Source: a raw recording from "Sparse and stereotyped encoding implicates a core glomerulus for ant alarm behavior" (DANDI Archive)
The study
The authors image odor-evoked calcium in the antennal lobe, the brain's first smell center, of living clonal raider ants (Ooceraea biroi). They ask how alarm pheromones are represented across its glomeruli and how alike this is between individuals.

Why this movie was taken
It is one of many recordings of several ants given alarm pheromones, general odorants or paraffin oil (negative control); nobody chose it for what it shows. A worker 98-104 days into adulthood receives 12% 6-methyl-5-hepten-2-one from 2.3 to 7.3 s. GCaMP6s in olfactory sensory neuron axons (ObirOrco-QF2, 15xQUAS-GCaMP6s) brightens as calcium rises. Two-photon imaging of the right antennal lobe; up is lateral, right is anterior, though the picture may be rotated or mirrored. 40 volumes, about 1.2 s apart, 0 to 47.18 s; 0.385 µm per pixel. Left: fluorescence, maximum projection of 8 of 33 planes (35-140 µm deep, 15 µm apart), dim planes brightened. Right: largest dF/F among the planes against the first two volumes, black 0% or less, white +227%; falls are not shown. Depth is collapsed. Sideways shifts were cancelled, but bleaching and depth drift were not; movement can cause speckle, patches or bright edges on the right.

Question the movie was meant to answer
Does fluorescence in the antennal lobe change around the odor, and if so where, when and for how long?

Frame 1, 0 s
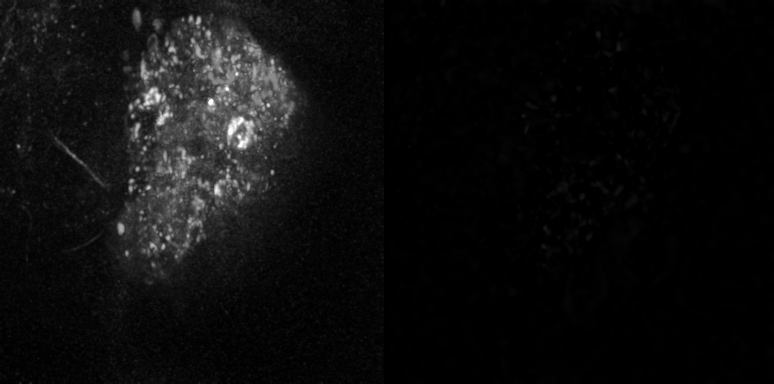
The antennal lobe is resting before the odor arrives. Olfactory sensory neurons in the antenna send their axons here, where they end in glomeruli, compact knots of neuropil in which they synapse onto projection neurons and local interneurons. In insects generally, neurons expressing the same odorant receptor converge on the same glomerulus, so the identity of an odor becomes a spatial pattern of active glomeruli; clonal raider ants have roughly 500 of them. Orco is the co-receptor that odorant receptors need to form working channels, so the Orco driver puts GCaMP6s in most of these axons, and the signal is sensory input rather than the lobe's output.

The labelled axons fill a dense, granular lobe, with a few brighter clusters and a ring-like one near its middle. That resting brightness probably reflects how much GCaMP6s and axon each spot holds as well as its calcium, so bright does not yet mean active. The dF/F map is almost empty, with only faint specks, but this volume is part of its own baseline and had to look quiet. From 2.3 s, 6-methyl-5-hepten-2-one, a ketone used as an alarm pheromone, will test whether calcium rises in a few glomeruli or broadly across the lobe.

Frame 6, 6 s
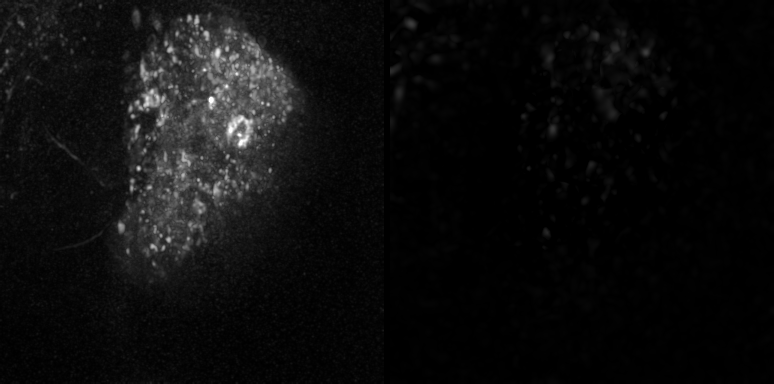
The odor valve has been open for nearly 4 s, but the sensory axons show no clear, strong calcium response yet. The silence is not decisive: in a related study with this preparation, the first five volumes served as the quiet baseline and peak responses were read from volumes 9-14 (PMC11265976), about 10-16 s on this clock. The dF/F map gains only weak, scattered specks across the lobe, and similar or brighter ones appear in the tissue outside it. These begin by about 2.4 s, when odor has barely started, so many probably reflect the brain shifting in depth. A thin fiber beside the lobe fades and changes course, as expected if different slices of tissue enter the imaged planes.

The ring-like cluster has not brightened relative to the lobe around it. A faint, smoother haze lies beyond it, with a small patch near it that stands out only at 6 s. Axon terminals there may be starting to take up calcium through voltage-gated channels, but this is a guess until the patch persists or grows. A broad, lobe-wide activation is not seen; the lobe as a whole dims by about 7%, probably through bleaching and drift.

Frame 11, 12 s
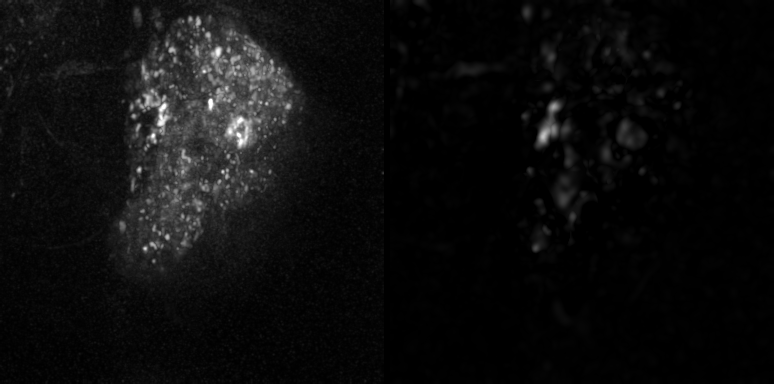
One glomerulus is probably starting to respond to the ketone, while the brain also moves. The ring-like cluster, about 11 µm across, gains fluorescence relative to the rest of the lobe, by about 12% at 8 s and 20% at 10-11 s, while still looking like a ring. A start just after the valve closes does not count against odor. In another recording of this ant, 4-methyl-3-hexanol drove compact glomerular responses from 7 s, peaking at 10-11 s; odor probably takes seconds to reach the antenna and build up. By 12 s dF/F also marks the cluster as a weak, rounded, glomerulus-sized patch.

The other new signals look more like displacement. The faint patch seen at 6 s is gone by 7-8 s. Streaks arise in the lower lobe at 10 s, then shift and fade; in a repeat of this odor in the same ant, similar streaks appear at both 5 and 10 s, as returning brain positions would produce. By 12 s a strong patch marks the cluster at the lobe's edge, which takes on a new, elongated outline just as a band comes into view outside the lobe.

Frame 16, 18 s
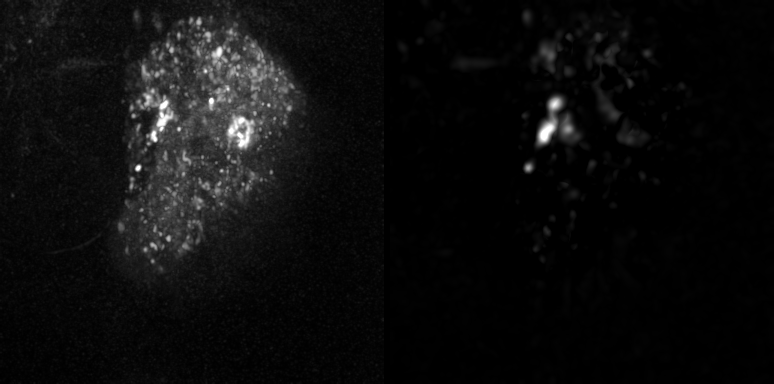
The glomerulus at the ring-like cluster probably keeps responding, well after the ketone pulse. Its fluorescence climbs to about 36% above its early level relative to the rest of the lobe by 18 s, while it remains a clear ring. A change of depth alone should change its outline. In a repeat of this odor in the same ant the same cluster brightens from about 8 s, and a ring-shaped glomerulus does so from 8-10 s in three recordings of other ants. In this ant it dims instead under 4-methyl-3-hexanol. Its dF/F patch weakens at 13 s, strengthens by 16 s and fades again, so that map also carries small movements.

The edge cluster's dF/F climbs too and resolves into two bright knots, while a small spot just below appears at 13 s and grows. These knots do not brighten at this time in the repeat. Their granules redistribute around a dark center, and a band outside the lobe stays positive, so depth drift probably carries brighter axon tissue into the planes; a slow local calcium rise is possible. Lower-lobe patches flare at 16-17 s and are nearly gone at 18 s, favoring repeated movement there.

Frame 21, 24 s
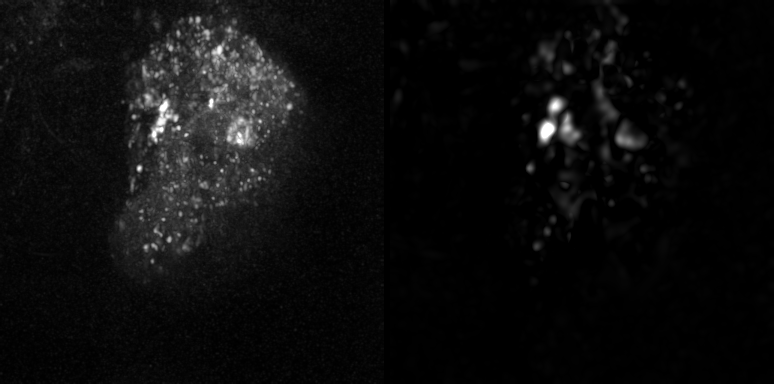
The ring-like glomerulus probably still carries a slow ketone response, some 17 s after the valve closed. Through 22-23 s it stays 29-38% brighter relative to the lobe than before the odor reached it, with little decay. Its dF/F patch is weak until 22 s, then brightens at 23-24 s. By 24 s the cluster itself is dimmer and less sharply outlined, as if it were passing between planes, so this late swing is better explained by depth than by a new burst of input. In this ant the glomerular responses to 4-methyl-3-hexanol include one that halves within about 7 s of its peak, so the response here, if real, is unusually prolonged; lingering odor or slow receptor shut-off could do this.

The two edge-cluster knots reach their highest level, and the small spot below them fades. Their long plateau suits axon-rich tissue resting at a new depth, although sustained local calcium is not excluded.

Lower-lobe axons flare at 22 s, along with a fiber outside the lobe, and quiet at 23 s. A similar faint haze appears there at 19 and 24 s, suggesting the brain revisits one position, perhaps through hemolymph pumping or muscle movement.

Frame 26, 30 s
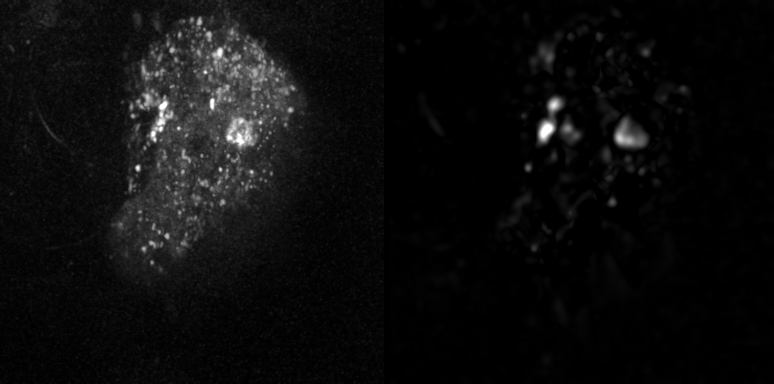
The glomerulus at the ring-like cluster probably stays active 23 s after the ketone, while movement decides how strongly its dF/F patch shows. The patch flickers from weak at 25 and 28 s to its strongest so far at 29-30 s, keeping its place and rounded outline. The cluster's own fluorescence swings much less and never returns to its early level, remaining 21-41% above it relative to the lobe. The cluster looks hollow at 25 and 28 s and filled at 30 s, so the flicker probably comes from different levels of the glomerulus lying in the planes. Repeated bursts in its axons are not needed to explain it.

At 28 s the patch is weak while much of the lobe is positive, and at 30 s it is strong while most of the lobe is quiet. A single whole-brain shift may therefore act differently at different depths, or the lobe may tilt.

Elsewhere, the lower-lobe haze returns in nearly the same shape at 27-29 s and fades by 30 s, as a brain revisiting one position would produce. The edge knots stay bright, shrinking only slightly, which still suits a lasting depth shift.

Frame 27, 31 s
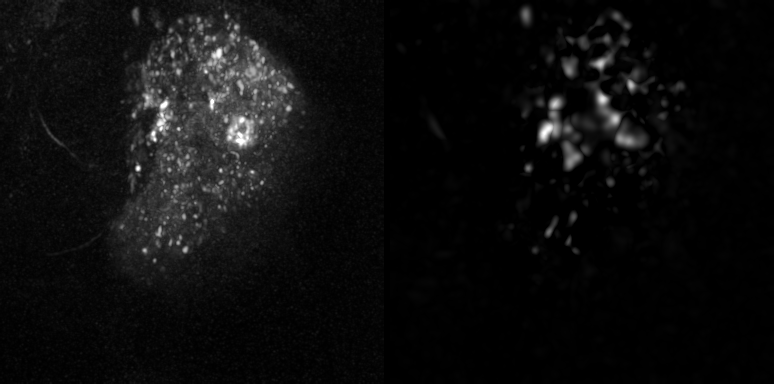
The lobe most likely made an abrupt movement between 30 and 31 s; a sudden wave of sensory input is less likely. Within one volume, patches appear across the upper and middle lobe, joined into a mesh around dark gaps, with short streaks in the lower lobe. Axons of many receptor types firing together could brighten many glomeruli, but the ketone valve closed about 24 s ago. The anatomy also changes: a curved fiber comes into view beside the lower lobe, a bright body appears outside its upper end, and the granules themselves rearrange or look stretched. The new patches therefore probably mark axon-rich tissue entering the imaged planes, although a few could hide real calcium rises.

The glomerulus-sized patch keeps its outline but dims by about a third, while the ring-like cluster beneath it turns from filled to hollow again. The cluster's own fluorescence does not drop with the patch and stays about 45% above its early level relative to the lobe. The patch's dimming is thus a matter of depth, and the glomerulus has probably kept its slow calcium rise. The edge knots persist through the jolt.

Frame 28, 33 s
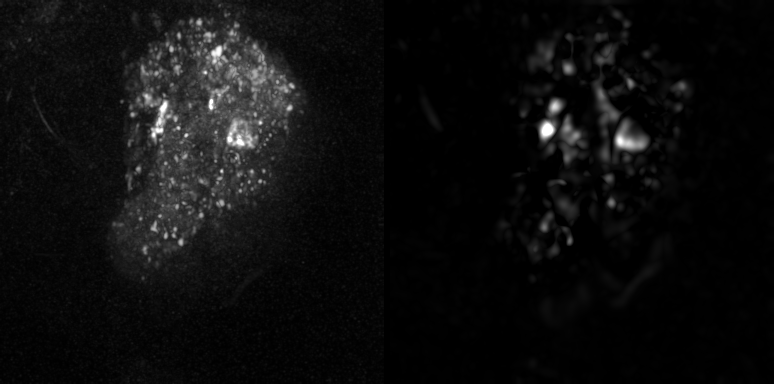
The lobe is probably still settling after its jolt, with no new wave of input that can be tied to the ketone some 25 s after the valve closed. The mesh of patches across the upper lobe breaks up within about one volume, leaving dimmer, reshaped remnants, while faint haze and hooked streaks return in the lower lobe. Outside the lobe, the body near its upper end and the curved fiber beside its lower part disappear, and a different fiber appears on the opposite side. Movement of tissue through the planes explains these changes together better than axons of many receptor types falling silent at once.

The glomerulus-sized patch rebrightens, mostly along its lower rim, as the ring-like cluster beneath it fills in and loses its sharp outline. The cluster's own fluorescence falls slightly at the same moment, so the patch's recovery is not a fresh calcium rise. The cluster still sits about 30% above its early level relative to the lobe, in keeping with a prolonged response underneath the movement. One edge knot also becomes rounder and brighter while the granules of its cluster merge into a streak, again favoring displacement.

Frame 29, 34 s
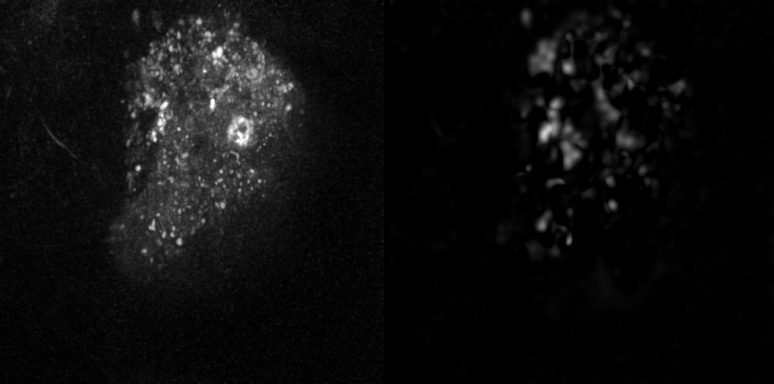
The lobe has probably shifted in depth again, to a position that matches neither 31 nor 33 s closely, and no new sensory input can be tied to the ketone about 27 s after the valve closed. The glomerulus-sized patch loses about two thirds of its dF/F within one volume, just as the ring-like cluster beneath it changes from filled and blurred to a crisp ring around a dark center. The cluster's own fluorescence does not fall with it. In this ring-like view, the one it had before the odor arrived, it is about a third brighter relative to the lobe than it was then. The patch's collapse is therefore a depth effect, and the slow calcium rise in those terminals has probably not ended.

The edge knots, steady for many seconds, dim and become joined by a bridge, while axon tissue beside them and at the upper edge brightens. Outside the lobe, the body near its upper end returns and the fiber beside its lower part fades. Such opposite changes in neighboring tissue suit displacement better than a shared calcium change.

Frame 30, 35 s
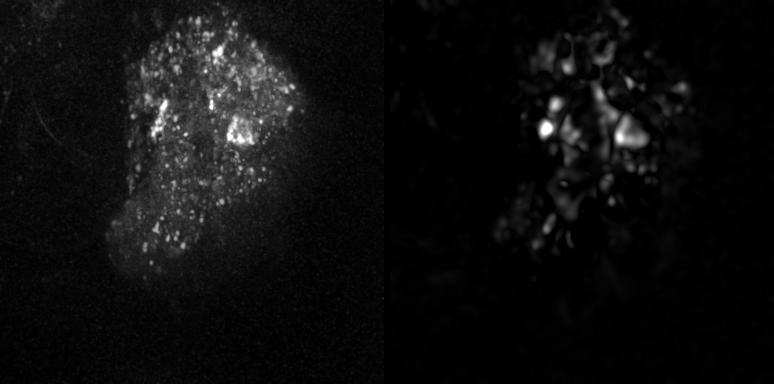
The lobe has probably swung partly back toward its position at 33 s, and no new sensory input can be tied to the ketone about 28 s after the valve closed. The glomerulus-sized patch rebounds within one volume, strongest along its lower rim, as the crisp ring-like cluster beneath it turns into a filled, irregular mass. Its dF/F more than triples, yet the cluster's own fluorescence rises only slightly, so most of the rebound comes from which part of the glomerulus lies in the planes. The lasting part, about 40% above its early level relative to the lobe, is the better sign of calcium in those terminals.

The edge knots separate again and the lower one becomes round and intense, while axon tissue at the upper edge dims and haze returns to the lower lobe. Outside the lobe, the body near its upper end vanishes, which calcium in the axons would not explain. Calcium rising in terminals inside the ring could itself make it look filled, so the changes outside the lobe are the stronger evidence for displacement; both can be happening together.

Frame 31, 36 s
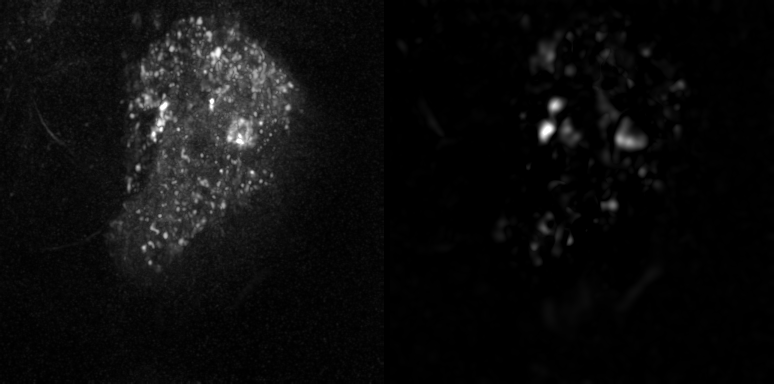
The lobe has probably returned close to the position it held at 30 s, before the jolt, and no new sensory input can be tied to the ketone about 29 s after the valve closed. Within one volume the streak leading to the glomerulus-sized patch fades strongly, and much of the upper-edge and central lobe haze goes with it, leaving a map much like that at 30 s. Outside the lobe, a thin fiber strengthens, another comes into view running toward the lower lobe, and faint bands appear below it. These changes beyond the labelled neuropil again favor displacement over many axon types falling silent together.

The glomerulus-sized patch loses over 40% of its dF/F and stays strongest along its lower rim, while the ring-like cluster beneath it looks rounder and partly hollow again. Its fluorescence also eases, but remains more than a quarter above its early level relative to the lobe, so the slow calcium rise in those terminals probably persists. The edge knots persist, the upper one somewhat brighter and the lower one more elongated, still without the clear decay expected of a brief odor response.

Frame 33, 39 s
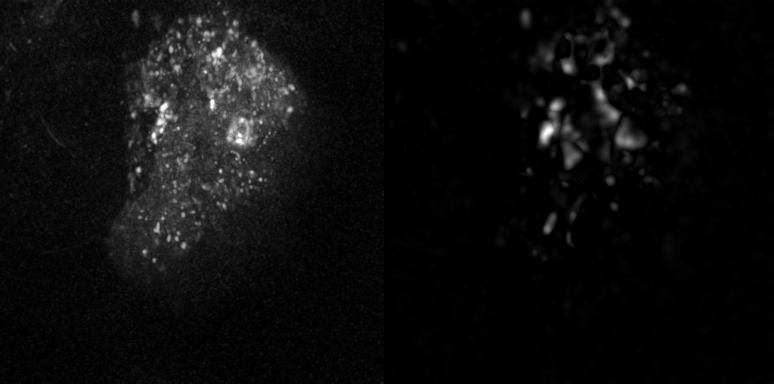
The lobe has probably drifted away from its 30 and 36 s position toward one resembling 31 s, more gradually this time, and no new sensory input can be tied to the ketone about 31 s after the valve closed. Over two volumes, patches grow around dark gaps in the upper lobe, the streak leading to the glomerulus-sized patch returns, and a wedge brightens below the edge knots. The lower-lobe specks give way to elongated streaks. Outside the lobe, the body near its upper end reappears, while the fiber running toward the lower lobe and the faint bands below it vanish, so tissue is probably moving through the planes again.

A bridge again joins the edge knots, and the upper one dims. The glomerulus-sized patch dims only slightly and its brightness spreads beyond the lower rim, although the ring-like cluster beneath it looks hollow. Brain position alone therefore does not set its brightness. The cluster stays 27-30% above its early level relative to the lobe, as expected if calcium in those terminals remains raised while the planes move through the glomerulus.

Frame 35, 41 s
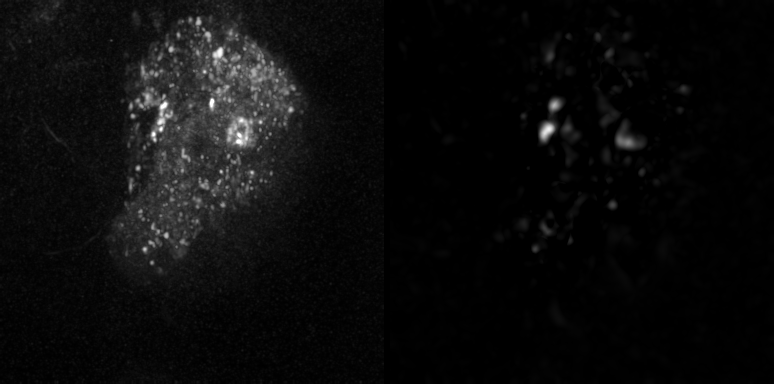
The lobe has probably returned to the position it held at 30 and 36 s, and no new sensory input can be tied to the ketone about 34 s after the valve closed. The upper-lobe mesh breaks up first, by 40 s, while the streak leading to the glomerulus-sized patch dims. The wedge below the edge knots follows by 41 s, and the lower-lobe streaks become a small ring of specks. Outside the lobe, the body near its upper end fades, while the fiber running toward the lower lobe and a faint band below it reappear, as at 36 s.

The glomerulus-sized patch shrinks back to its lower rim over a partly hollow cluster, again as at 36 s, so its shape follows the brain's position. The cluster's own fluorescence is still about a quarter above its early level relative to the lobe, a little less than at its peak, so the slow calcium rise there may be easing but has probably not ended. The edge knots separate again and stay bright, though below their level at 24 s.

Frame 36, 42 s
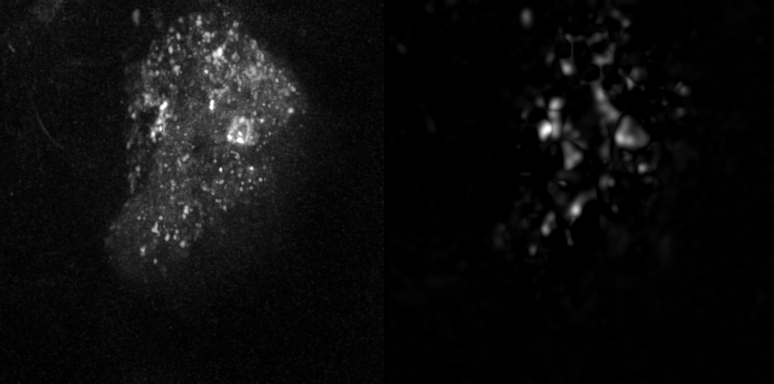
The lobe has probably jumped again within one volume, to a position that shares features with 39 s without matching it closely, and no new sensory input can be tied to the ketone about 35 s after the valve closed. The upper-lobe mesh around dark gaps, the streak leading to the glomerulus-sized patch and the wedge below the edge knots all return together, while the lower-lobe ring of specks gives way to streaks. Outside the lobe, the body near its upper end reappears and the fiber running toward the lower lobe disappears, so a joint calcium change in many axons is not needed to explain the set.

The glomerulus-sized patch nearly doubles in dF/F and broadens beyond its lower rim over a hollow-looking cluster. The cluster's own fluorescence rises by under a tenth, to about 35% above its early level relative to the lobe, so most of this swing is again depth laid over a lasting rise. The upper edge knot dims and a bridge again joins the pair. Such irregular jumps suit muscle or hemolymph movement, though the cause is not visible.

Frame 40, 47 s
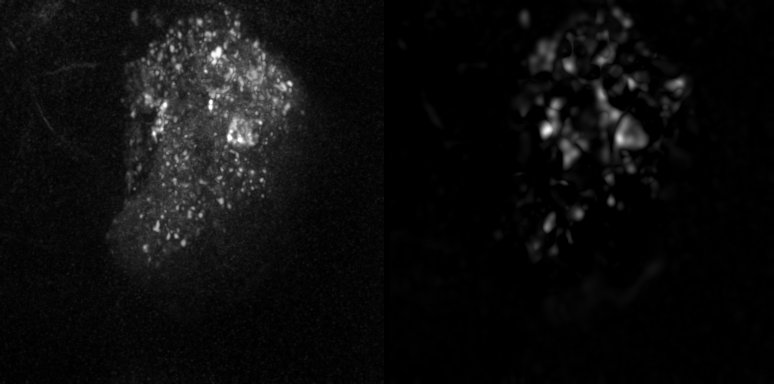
The ring-like glomerulus probably ends the recording with its slow ketone response not fully over, while the lobe keeps creeping in depth. Some 40 s after the valve closed, the cluster is still about 25-30% above its early level relative to the lobe. Its raw fluorescence has fallen back to about where it began as the whole lobe dims by about a quarter, so this persistence depends on bleaching being shared. Its dF/F patch brightens at 46 s, along with much of the lobe, which by itself says little about input there.

The streak and the bridged edge knots persist, while haze spreads at the upper lobe from 44 s and a patch at the lobe's edge beyond the glomerulus nearly doubles at 45 s and stays. Lower-lobe haze flares at 46 s and eases a volume later. Outside the lobe, a thin fiber comes into view and a faint band appears below by 47 s, so tissue is still moving through the planes.

Overall, most of the fluorescence changes were irregular and came with movement, but one glomerulus brightened steadily from about 8 s and stayed bright, which suits a ketone response.

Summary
Olfactory sensory neurons carry odor signals from the antenna into glomeruli of the antennal lobe. GCaMP6s in their axons should brighten when firing opens calcium channels at the terminals, then fade as calcium is pumped out. Here the axons showed no clear response while the 6-methyl-5-hepten-2-one valve was open (2.3-7.3 s). From 7-8 s one glomerulus, the ring-like cluster, probably began to respond: relative to the rest of the lobe it gained about 20% by 10-11 s and 35-40% by 18-22 s, and was still 25-30% up at 47 s. Its dF/F patch, by contrast, swung from volume to volume with the view of the cluster. Two knots at the lobe's edge appeared at 11-12 s, grew until about 24 s and then slowly weakened. From 30-31 s, patches across the upper lobe appeared and broke up repeatedly. Fibers and bodies outside the lobe came and went with them, so the brain was probably shifting in depth throughout.

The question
Fluorescence probably changed with the odor in one place. The ring-like glomerulus brightened from about 8 s, just after the valve closed, and stayed raised for over 30 s. That lag fits this preparation: a related study read peak responses from volumes 9-14 (PMC11265976), and in this ant 4-methyl-3-hexanol drove other glomeruli from 7 s, peaking at 10-11 s. The same cluster brightened when the ketone was repeated in this ant, and a ring-shaped glomerulus did so in three recordings from other ants, whereas here it dimmed under 4-methyl-3-hexanol. I hold this with moderate confidence, because depth drift is strong, no paraffin-oil trial was compared, and it is not proven that the ring is the same glomerulus in each ant. No compact rise and decay like those driven by 4-methyl-3-hexanol was found elsewhere. The edge knots, which did not rise on this schedule in the repeat, and the upper-lobe patches (31-47 s) are better explained by movement. A strong, widespread response is unlikely; a small one, a decrease, or one in planes not shown cannot be excluded.

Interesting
1. The ring-like glomerulus stays bright for over 30 s, whereas a glomerulus driven by 4-methyl-3-hexanol in this ant halves about 7 s after its peak. Lingering ketone or slow receptor shut-off could explain this; both are guesses. Measuring odor at the antenna, with a calcium-insensitive red label to remove depth changes, would separate them.

2. The brain seems to return to a few positions: similar patterns recur at 30, 36 and 41 s, at 31 and 39 s, and at 35 and 46 s. Muscle contraction or hemolymph pumping could do this. I am fairly sure of the recurrence, not of its cause. Filming muscles or the antennal pumping organs during faster imaging would test it.

3. Resting axons look granular rather than filling smooth glomeruli (0 s). The granules could be axonal swellings or GCaMP6s accumulating with age; this is a guess, and total lobe GCaMP6s did not differ between the younger and older ants compared in one study (PMC11265976). Synapsin and GCaMP staining in young and old ants would test it.

